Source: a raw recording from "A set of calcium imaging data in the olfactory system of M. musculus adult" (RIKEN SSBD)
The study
Two-photon GCaMP imaging in living adult mice of olfactory sensory neurons, their axon terminals in bulb glomeruli, and mitral/tufted cells. Activity is compared across kinds of nasal airflow and during odors at several dilutions.

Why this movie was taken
It is one of many recordings, here of the olfactory bulb with benzaldehyde 1:10000 under continuous airflow instead of sniff pulses; a companion movie uses periodic airflow (one artificial sniff per 0.6 s). Odor, dilution, airflow and cell type (mitral/tufted dendrites in glomeruli) are inferred, partly from file labels; the GCaMP variant is not recorded. Both panels show the same 509 x 24 µm strip, 0.66 µm per pixel, enlarged 3x. Top: gray fluorescence, lightly smoothed. Bottom: dF/F against the 41-46 s mean, blurred 4 µm: black no change, red +30%, yellow +80%, white +150% or more, blue -25%, cyan -50%. There are 188 frames, 0.106 s apart, each the mean of 3 scans, covering 41.0-60.8 s of a 315 s recording. Stimulus times are not recorded; the first of six odor presentations is inferred to start near 48 s, and the odor may be pulsed. Motion, bleaching and detector offset are uncorrected.

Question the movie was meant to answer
Does calcium fluorescence change around the inferred odor time under continuous airflow, and if so where, when and in which direction?

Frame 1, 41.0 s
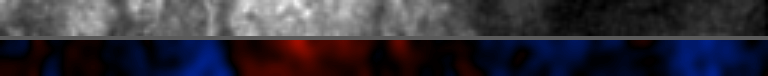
The strip probably crosses several glomeruli in the olfactory bulb of a living mouse, with GCaMP reporting calcium in the dendritic tufts of mitral and tufted cells. Each glomerulus normally collects axons from sensory neurons expressing one odorant receptor. Their glutamate depolarizes the tufts, and calcium enters through voltage-gated channels and NMDA receptors. Periglomerular and short-axon cells can oppose this excitation, so an odor may raise calcium in some glomeruli and lower it in others. In other work, many sensory neurons also respond to airflow pressure, and sniffing packages their input into rhythmic bursts. Here steady airflow removes the imposed rhythm, testing whether dilute benzaldehyde still drives these output neurons.

About 7 s before the inferred odor, the network already appears active rather than silent. The brightest stretch of neuropil sits about 5-10% above its own 41-46 s average, reaching 20% in one patch, while the stretch across a narrow dark gap and the far end of the dim neuropil sit slightly below theirs. Such patchiness fits spontaneous or airflow-driven activity differing between glomeruli, though one frame cannot separate that from tissue motion. Resting brightness itself probably reflects sensor expression and focal depth as well as calcium.

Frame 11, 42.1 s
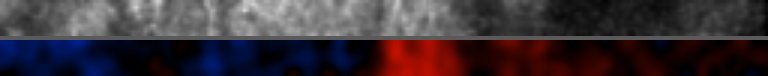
Without any odor expected yet, neighboring glomeruli fire brief calcium transients at different times. Tufts in the brightest neuropil rise together to about 15-17% above their average by 41.1-41.2 s, with patches near 25%, fall back within about 0.3 s, and dip slightly below it by 41.8 s. The adjoining, dimmer stretch is also slightly below its average then, but by 42.1 s it has jumped to about +20% across its whole width, while the first stretch stays low.

That sharp border suggests the second stretch is a separate glomerulus whose tufts act as a unit. In other work, gap junctions, shared glutamate and bursting external tufted cells synchronize tufts within a glomerulus; residual airflow-driven input could trigger such bursts here. The tissue pattern stays in place, which makes lateral motion a poor explanation, though focal shifts remain possible, especially given the very quick fall after 41.2 s. An odor response must therefore outlast or exceed these spontaneous events.

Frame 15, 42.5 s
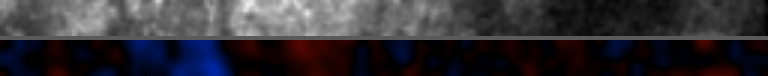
The second glomerulus ends its burst while the brightest glomerulus beside it begins a weaker one, so the two sets of tufts are active in sequence rather than together. Calcium in the second is already easing at 42.2 s, at about +14%, and falls steadily across the whole width to about its average by 42.4-42.5 s. That is probably the end of spiking, followed by pumps and exchangers clearing calcium, with sensor unbinding limiting how quickly the signal drops. The brightest tufts climb from slightly below average to about +7% by 42.4 s, then start to ease.

On its other side, across a narrow dark gap, neuropil stays about 10% below average. That sharp border supports separate glomerular units and argues against a shared brightness change. Lateral inhibition could stagger neighbors like this, but independent bursting would look the same over so few events. With odor still not expected, this remains baseline activity.

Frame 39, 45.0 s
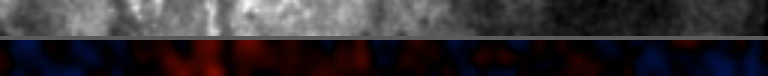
The brightest glomerulus and the tufts across the dark gap now alternate. Gap-side calcium climbs from about 10% below average at 42.9 s to +14% at 43.2 s, while the brightest dips about 10%. Within 0.2 s the order reverses: the brightest bursts across its whole width to about +20% at 43.4-43.5 s, its largest event so far, as the gap-side tufts fall below average. They then return to +15% at 43.8 s as the brightest subsides. The outermost stretch keeps different time, near +14% at 43.6 s and again around +13% at 44.1-44.2 s, when its gap-side neighbor is at average. That suggests two glomeruli there.

The alternation is not a fixed rule. By 44.5-44.6 s the brightest and gap-side tufts are both about 10-14% below average, and at 44.9 s both rise, with the second glomerulus, by about 6-9%. Lateral inhibition could contribute to the first exchange, but this mix of opposite and matched changes fits largely independent bursting with occasional common drive. Because the reference average includes bursts, the dips may simply be pauses between them rather than active suppression.

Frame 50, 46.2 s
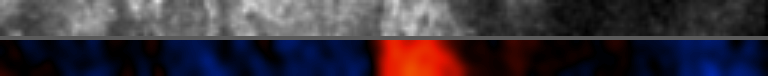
The second glomerulus fires another all-at-once burst, the largest calcium event so far. Its tufts sit near their average at 46.0 s, then reach about +30% across the whole unit by 46.2 s, nearer +40% at its center. The brightest glomerulus right beside it stays slightly below average, and the tufts across the dark gap drop from about +15% to just below average. A rise this fast with so sharp a border fits synchronized spiking, probably started by external tufted cells and spread through gap junctions and shared glutamate. It also strengthens the case that this stretch is a separate glomerulus.

Just before, at 45.2-45.4 s, this glomerulus and the brightest one dipped together by roughly 6-10%, then recovered. A shared pause in drive or a small focal shift could explain that, but neither would easily produce the confined burst. Because the unit fired similarly near 42.1 s and odor is not expected for about 2 s, spontaneous activity remains likelier than a benzaldehyde response.

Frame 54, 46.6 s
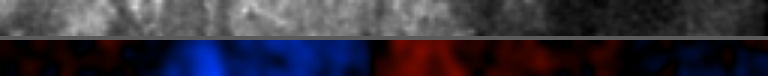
The second glomerulus holds its burst for about 0.3 s and then shuts down quickly. Its tufts stay near +30% through 46.4 s and fall to roughly +10% by 46.6 s, whereas the weaker burst near 42.1 s began to fade at once. This plateau and steep drop suggest sustained spiking that ends abruptly, with pumps and exchangers then clearing calcium. At 46.5 s both flanks of the unit have dropped a little more than its center, so its tufts may not all stop together, although a single frame of unevenness could also reflect slight motion.

On its other side, a patch of dim neuropil rises to about +15-20% at 46.4 s and then eases, perhaps a neighboring unit sharing some drive. Meanwhile the gap-side tufts sink to about 13-15% below average and the brightest glomerulus remains modestly low. Lateral inhibition could produce that contrast, but the gap-side tufts stay low as the burst fades, so an independent pause fits equally well. The burst's brevity supports spontaneous activity before the expected odor.

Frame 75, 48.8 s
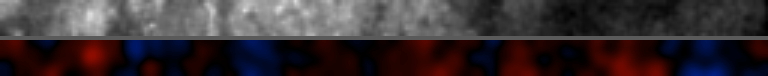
The glomeruli keep taking turns, and the inferred odor time near 48 s passes without a clear benzaldehyde response. Tufts in the brightest glomerulus swing from about 9% below average to about +20% across the whole unit by 46.9 s, then return to baseline by 47.4 s. Meanwhile the second glomerulus is up to about +17% at 47.2 s, and by 47.8-47.9 s the outermost stretch reaches about +16-18% while the brightest is again about 10-12% low. Its rise without the gap-side tufts, which stay below average, strengthens the case that these are two glomeruli.

After 48.1 s the second glomerulus fires briefly to nearly +20% at 48.3 s and the outermost stretch to about +14% at 48.5-48.6 s. By 48.8 s only small rises of about 5-7% remain in these two and in the dim neuropil. None exceeds earlier bursts. The gap-side dip began before 48 s, so it is poor evidence for odor-evoked inhibition. Odor may not yet have reached the receptors, may start later than inferred, or may barely drive these glomeruli at this dilution.

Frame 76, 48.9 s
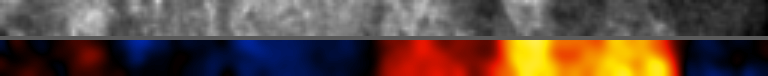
The first strong candidate for a benzaldehyde response begins here: tufts in the dim neuropil beyond the second glomerulus take up calcium almost at once. They go from near their average to about +55-75% within one 0.1 s frame, roughly twice the largest earlier burst in any unit, and the tissue itself brightens, so ratio noise is not the cause. The uncorrected detector offset would, if anything, understate the percentage in such dim tissue. Sharp borders argue against a focal shift, and the farthest dim stretch, past one such border, does not respond at all. The rise is weakest in the middle, but that is also the dimmest part, where the offset dilutes the ratio most, so one unit remains as likely as two.

Receptor neurons probably deliver synchronous glutamate here, with external tufted cells amplifying it into spiking. About 0.9 s after the inferred onset is plausible for odor delivery and transduction. The second glomerulus begins to rise in the same frame but only to about +23%, within its spontaneous range; the matched onset suggests shared drive, with slower or later recruitment in that unit. The brightest glomerulus dips by about 7%, which could be lateral inhibition or another ordinary pause. Persistence will be the test.

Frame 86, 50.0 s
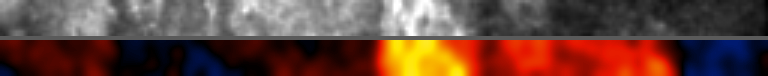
The candidate response becomes convincing: both the second glomerulus and the dim neuropil beyond it stay activated for a full second, in two bursts. The dim tufts lead, peaking at about +80-115% by 49.0-49.2 s, and already fall at 49.3 s, when the second glomerulus reaches its peak of about +100%, three times its largest spontaneous burst. The dim tufts bottom out at 49.5 s and rebound to about +90% at 49.7 s; the second follows about 0.1 s later, at +97% by 49.8 s. By 50.0 s both are falling again. The second glomerulus keeps more calcium throughout, about +63% in its trough and +70% now, against +30-40% and +25-30% in the dim tufts, perhaps because its spiking continues or its calcium clears more slowly.

This shared rhythm of 0.5-0.6 s probably reflects common drive, such as pulsed odor or breathing-related input; coupled external tufted bursting is another possibility. The outermost stretch joins more weakly, with its largest rise so far, about +25% at 49.2-49.3 s, while the farthest dim stretch stays flat. The brightest glomerulus alternates, about 5-8% below average at the peaks and 5-7% above around the troughs. That makes lateral inhibition more plausible than at 48.9 s, though two cycles cannot prove it and the swings are within its ordinary range.

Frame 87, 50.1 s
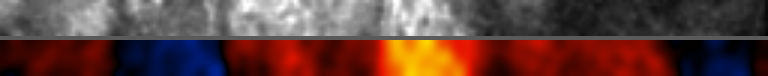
The brightest glomerulus becomes active as its odor-activated neighbors quiet, extending the alternation seen over the last second. Its tufts rise together within one frame from about +6% to roughly +14%, nearing +25% in one patch. Meanwhile calcium keeps falling in the second glomerulus, to about +60%, and in the dim tufts beyond it, to about +15%, as clearance probably outpaces entry between bursts.

Release from lateral inhibition would fit: as the strongly driven glomeruli spike less, short-axon and periglomerular cells would restrain this one less. But the rise is within its spontaneous range, so an ordinary burst that happens to fall in the trough would look the same. The gap-side tufts drop at the same time, from near average to about 8% below, while the outermost stretch barely changes. These opposite changes across sharp borders argue against a shared focal shift, and show that the neighbors' trough does not release every glomerulus.

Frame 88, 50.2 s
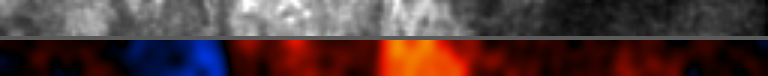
The odor-activated glomeruli keep quieting, and the dim tufts beyond the second glomerulus are now nearly back at baseline. Calcium there falls within one frame from about +15% to +5%, with about +10% left toward the far side. That remnant is too small to show whether one or two units respond. The second glomerulus also declines, but only to about +45%, so its tufts probably still spike or clear calcium more slowly, whereas drive to the dim tufts has largely paused.

If the 0.5-0.6 s rhythm were strict, calcium should be turning up again about now. Continued decline means the next input is late, weaker or absent, so a regular pulse is less certain. The brightest glomerulus also eases, to about +11%, as its neighbors quiet, which weakens release from lateral inhibition and suits a brief ordinary burst. Because the outermost stretch dips too, a slight focal shift may exaggerate the shared drop. The gap-side tufts sit about 12% below average.

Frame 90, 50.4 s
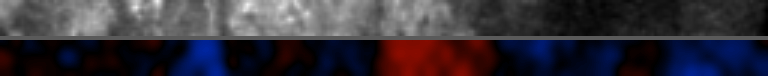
The first odor-linked episode is ending: the second glomerulus has now probably stopped spiking too. Its calcium falls from about +45% to roughly +25% at 50.3 s and +14% at 50.4 s, nearly halving each frame, faster in proportion than its earlier decline. That suggests ongoing spiking held it up until about 50.2 s and then ceased, leaving pumps and exchangers to clear calcium. So fast a drop weakens the earlier idea that this glomerulus simply clears calcium slowly.

The dim tufts slip only a few percent below average, too little to tell lingering inhibition or afterhyperpolarization from a small focal shift. With no rebound about 0.6 s after the last peak, either the rhythm is not strict or its drive has stopped after two cycles. The brightest glomerulus settles near average rather than rising as its neighbor quiets, further weakening release from lateral inhibition. Gap-side tufts partly recover, staying low mainly beside the gap.

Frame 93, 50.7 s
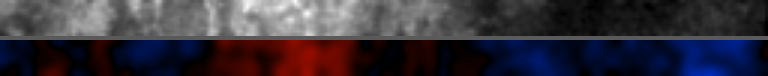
The glomeruli return to taking turns at low amplitude, as before the odor. The second glomerulus finishes clearing calcium, reaching about baseline by 50.5 s. In that frame the outermost stretch rises across its width to roughly +8%, then fades by 50.7 s. As it fades, tufts in the brightest glomerulus climb over two frames to about +10%. Both events fit ordinary spontaneous bursts. The brightest glomerulus rises only after its neighbor has gone quiet, so delayed release from inhibition remains possible but isn't needed.

The strip beside the dark gap stays about 15% low until 50.6 s, then recovers within one frame as the brightest glomerulus rises, while the rest of the gap-side tufts dip slightly. This strip may share input with the brightest glomerulus, although blur across the narrow gap or slight motion could mimic that. The dim tufts sit only about 3-5% low. The farthest stretch is lower, near -10%, but it lies past the border where the odor response stopped and probably belongs to another glomerulus, so its low is not evidence of post-odor suppression.

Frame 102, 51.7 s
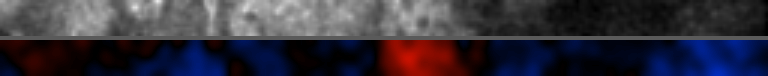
The glomeruli keep bursting spontaneously, and now the brightest and second ones overlap instead of taking turns. Tufts in the brightest glomerulus hold roughly +6-13% from 50.8 to 51.5 s, longer than their earlier bursts. The second glomerulus rises from just below average to about +10% at 51.2 s and +15% at 51.4 s. The brightest then drops about 6% below average by 51.6 s, while the second persists, at about +16% by 51.7 s. Reciprocal inhibition would not readily allow that overlap, though delayed inhibition could still have ended the brightest's burst.

The dim tufts do not join the second glomerulus, unlike at 48.9-50.0 s. Their earlier joint activity therefore probably came from shared odor-linked drive rather than fixed coupling. In the farthest stretch, which the odor did not activate, calcium nears average around 51.1 s, then falls to about 14% below by 51.6 s while the dim tufts barely change, further evidence of a separate unit. The gap-side strip stays low at 51.1-51.2 s despite the brightest's activity, weakening the shared-input idea.

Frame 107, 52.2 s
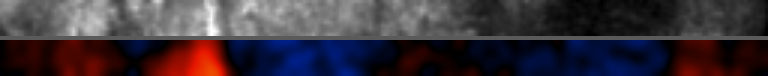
The gap-side tufts now fire their largest burst so far, ending the low spell they had shown on and off since before the odor. Calcium rises from about 6% below average at 51.8 s to roughly +7% at 51.9 s, pauses, then climbs to about +24% by 52.2 s, and +30-40% toward the dark gap. The stepwise rise suggests spiking that recruits more tufts, and the gradient suggests uneven activation within one unit. Rebound after lifted inhibition is possible, as is a late odor-linked effect, but an ordinary burst would look the same.

The second glomerulus stops bursting: it peaks near +19% at 51.8 s, halves within a frame, lingers, then nears baseline. The brightest glomerulus, briefly up with it, sinks to about 7% below average. The farthest stretch swings within a frame from slightly low to about +6%, while the dim tufts beside it stay slightly low. That again sets it apart as its own unit, one the odor did not visibly activate.

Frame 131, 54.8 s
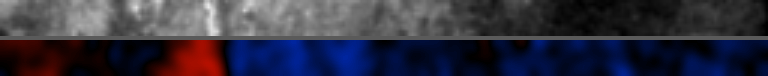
The glomeruli are back to brief, staggered bursts, with no second episode like the joint activation of the second glomerulus and dim tufts at 48.9-50.0 s. The gap-side burst peaked at about +32% at 52.3 s and had collapsed to near average by 52.6 s. These tufts were about 5-7% low at 53.1 and 53.9 s, then fired again from 54.3 s, peaking at about +28% at 54.7 s and falling to +17% by 54.8 s. Recurrence makes spontaneous bursting likelier than a late odor effect.

The brightest glomerulus rises to about +16% at 52.9 s, with the outermost stretch and the second glomerulus each up about 10%, drops to 14% below average by 53.3 s, then fires alone to about +17% at 54.0 s. It is still slightly up when the gap-side tufts rise at 54.3 s but about 7-11% low at their peak and after, so a fixed inhibitory link remains unlikely. The outermost stretch takes little part in the gap-side bursts, supporting two glomeruli. The farthest stretch rises to about +8% at 54.2-54.3 s without the dim tufts, further supporting a separate unit. Any ongoing benzaldehyde drive has probably stopped, adapted or become too weak to detect here.

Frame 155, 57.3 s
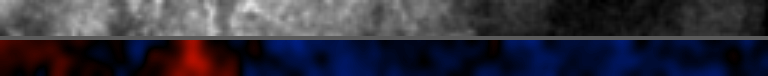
The glomeruli keep passing brief bursts around, with no second odor-like episode. The gap-side tufts lose their calcium quickly, from about +17% to 10% below average by 55.2 s, when the second glomerulus is up to roughly +12%. At 55.6 s the brightest and second are both up by about 6-8%, and parts of the dim tufts rise weakly, by no more than 5%, around 55.7 s. Brief shared drive could explain this overlap, but it is far weaker than at 48.9-50.0 s and gone by 56.0 s, so it is poor evidence for renewed benzaldehyde input.

As that fades, the gap-side tufts fire another strong burst, to about +24% at 55.8 s, again strongest toward the dark gap, while their neighbors stay near average. They are at or slightly below average from 56.0 to 56.9 s, then rise to about +12% at 57.2-57.3 s, this time strongest mid-unit rather than toward the gap. The outermost stretch takes no part in the 55.8 s burst and only weakly in this one, so the two still look like separate glomeruli. The second glomerulus also fires briefly, to +12% at 57.1 s. The dim tufts' lows of a few percent could reflect bleaching or focal drift as easily as suppression.

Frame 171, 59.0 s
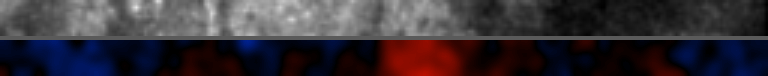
The gap-side tufts fire two bursts, the second among their largest, again without the dim tufts that marked the odor episode. They reach about +19% at 57.5 s. At 57.6 s these tufts, the outermost stretch, the brightest glomerulus and the second glomerulus are all modestly high, about +5-13%, and the second goes on to +17% at 57.7 s. Shared airflow- or breathing-related drive could explain this, as could a small focal shift. The dim tufts barely join, so it does not resemble the benzaldehyde response.

At 58.2 s, gap-side calcium reaches about +30% overall and +40-50% toward the dark gap, fading away from it as at 52.2 s, then nears baseline by 58.5 s. The repeated gradient suggests the same part of this unit is recruited most strongly, and the confinement makes tissue motion less likely. As it fades, the outermost stretch rises to about +8-11% until 58.6 s. The brightest glomerulus stays near average during the gap-side burst but falls about 14% below at 58.7 s, beside a weaker one, so simple inhibition scaling with its neighbor's activity fits poorly. At 59.0 s the second glomerulus fires alone, to about +16%, within its spontaneous range.

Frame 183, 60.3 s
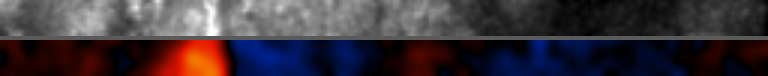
The gap-side tufts fire another large, abrupt burst, after their neighbors have taken quieter turns. The second glomerulus peaks at about +23% at 59.1 s and is nearly at baseline by 59.4 s. The brightest glomerulus then rises as a unit to roughly +13-15% at 59.6-59.7 s and fades by 60.0 s. The strip beside the dark gap is up by about 7-9% then too, but it had already reached +13% a frame earlier, so shared input is only weakly supported and blur across the gap could contribute.

Within one frame, from 60.2 to 60.3 s, gap-side calcium jumps from near average to about +37%, its largest burst yet, reaching about +45% toward the gap, and the tissue visibly brightens. The repeated gradient suggests that the same tufts are recruited most strongly, probably by synchronized spiking. The brightest glomerulus is about 7% below average, but it was already that low at 60.2 s, before the burst, so inhibition from these tufts' burst cannot have started that dip. The dim tufts remain quiet, so this does not look like a renewed benzaldehyde response.

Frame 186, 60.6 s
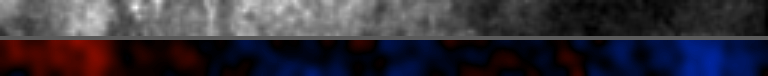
The gap-side tufts end their burst as abruptly as it began. Their calcium falls from about +37% to +27% by 60.4 s, +11% by 60.5 s and nearly baseline by 60.6 s. Spiking probably stopped around 60.3-60.4 s, leaving pumps and exchangers to clear calcium. The brightest glomerulus recovers from about 7% below average to near it by 60.5 s. Lifting lateral inhibition could do that, but the change is small and the dip had begun before the gap-side burst.

The outermost stretch rises to about +10% at 60.4 s, near +20% on its inner side, dips, then rises across its width to about +9% as the gap-side tufts quiet, again supporting separate units. The farthest stretch, beyond the dim tufts, falls to about 11% low, where focal drift or bleaching could contribute; the dim tufts themselves stay near average.

Near the movie's end, only the joint activation of the second glomerulus and dim tufts at 48.9-50.0 s remains a convincing benzaldehyde candidate. Without repeat presentations or recorded stimulus times, its link to odor stays inferred.

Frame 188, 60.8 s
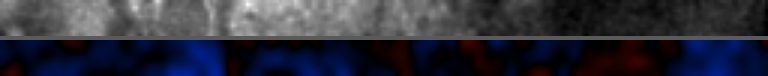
The outermost glomerulus ends its burst, and the gap-side tufts sink below average after theirs. Outermost calcium falls from about +9% to +5% at 60.7 s, then slightly below average by 60.8 s, probably as spiking stops and pumps clear calcium. Gap-side calcium drops over the same frames to about 10% low, most deeply toward the dark gap, where the recent burst was strongest. Afterhyperpolarization or feedback inhibition from periglomerular cells could produce this, but similar lows also occurred without a preceding burst, and a slight focal shift could add to it. The brightest glomerulus stays slightly low, so it is not released as these neighbors quiet. The farthest stretch also stays low, while the dim tufts are near average.

The recording thus ends in ordinary staggered activity. Under continuous airflow, calcium rose strongly and jointly about 0.9 s after the inferred odor onset, in the second glomerulus and the dim tufts beyond it but not in the farthest stretch, for a little over a second. Consistent odor-evoked decreases were not established.

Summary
Mitral and tufted cell tufts gather receptor-neuron glutamate within each glomerulus. Synchronized spiking lets calcium in, pumps clear it, and GCaMP reports the balance. Here about six sharply bordered stretches of neuropil behaved as units, probably separate glomeruli.

From 41.0 to 48.8 s, before any clear odor effect, they fired brief, staggered bursts, mostly +10-30% and lasting a few tenths of a second. The second glomerulus, for example, burst near 42.1 s and again at 46.2-46.6 s. At 48.9 s the dim tufts jumped to about +55-75% as the second glomerulus began to rise. The dim tufts peaked at 49.0-49.2 s and 49.7 s, the second glomerulus about 0.1 s later, both near +90-100%. By 50.2 s the dim tufts were nearly at baseline while the second glomerulus held about +45%, clearing by 50.5 s. Staggered bursting then resumed. The gap-side tufts fired most strongly, at 52.3, 54.7, 55.8, 58.2 and 60.3 s.

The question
Yes for increases, with a caveat about timing. Calcium rises strongly under continuous airflow about 0.9 s after the inferred onset, in the second glomerulus and the dim tufts beyond it. The 48.9-50.0 s frames show this best, and 50.2-50.5 s shows its end. The outermost stretch joins weakly near 49.2 s; the farthest does not. In the companion recording of the same strip under periodic airflow, the same two stretches rise within 0.1 s of the same time, which supports a stimulus-locked response.

Decreases are not established here: the brightest glomerulus dipped only 5-8%, within its usual range, and gap-side lows began before 48 s and recurred. In the companion the brightest stayed about 20-33% low throughout the response, losing its usual sniff-locked rises, so odor-linked suppression may depend on airflow. Without recorded stimulus times, repeats or an odor-free control, neither recording proves benzaldehyde was the cause.

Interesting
1. The odor-linked episode had two peaks 0.5-0.6 s apart, although airflow was continuous. The companion shows two peaks at nearly the same times, and activity here outside the episode lacks the companion's strong 0.6 s rhythm. Pulsed odor delivery is therefore the likeliest cause, ahead of breathing-related input or external tufted bursting. Confidence is moderate. Recording odor valves and respiration would test it.

2. The second glomerulus peaked later and held its calcium longer than the dim tufts, then fell quickly at 50.2-50.4 s. Stronger receptor input may have prolonged its spiking; slow clearance fits poorly. Confidence is moderate: an uncorrected detector offset changes the dim tufts' percentages but not their timing. Imaging receptor terminals and tufts together across dilutions would separate input from output.

3. Gap-side bursts were repeatedly strongest toward the dark gap (52.3, 54.7, 55.8, 58.2 and 60.3 s), though not at 57.3 s. A subset of tufts may lead recruitment, or sensor expression or a neighboring unit may shape the gradient. Confidence is low to moderate. Sparse labeling with faster imaging and a structural marker could identify those cells and exclude motion.

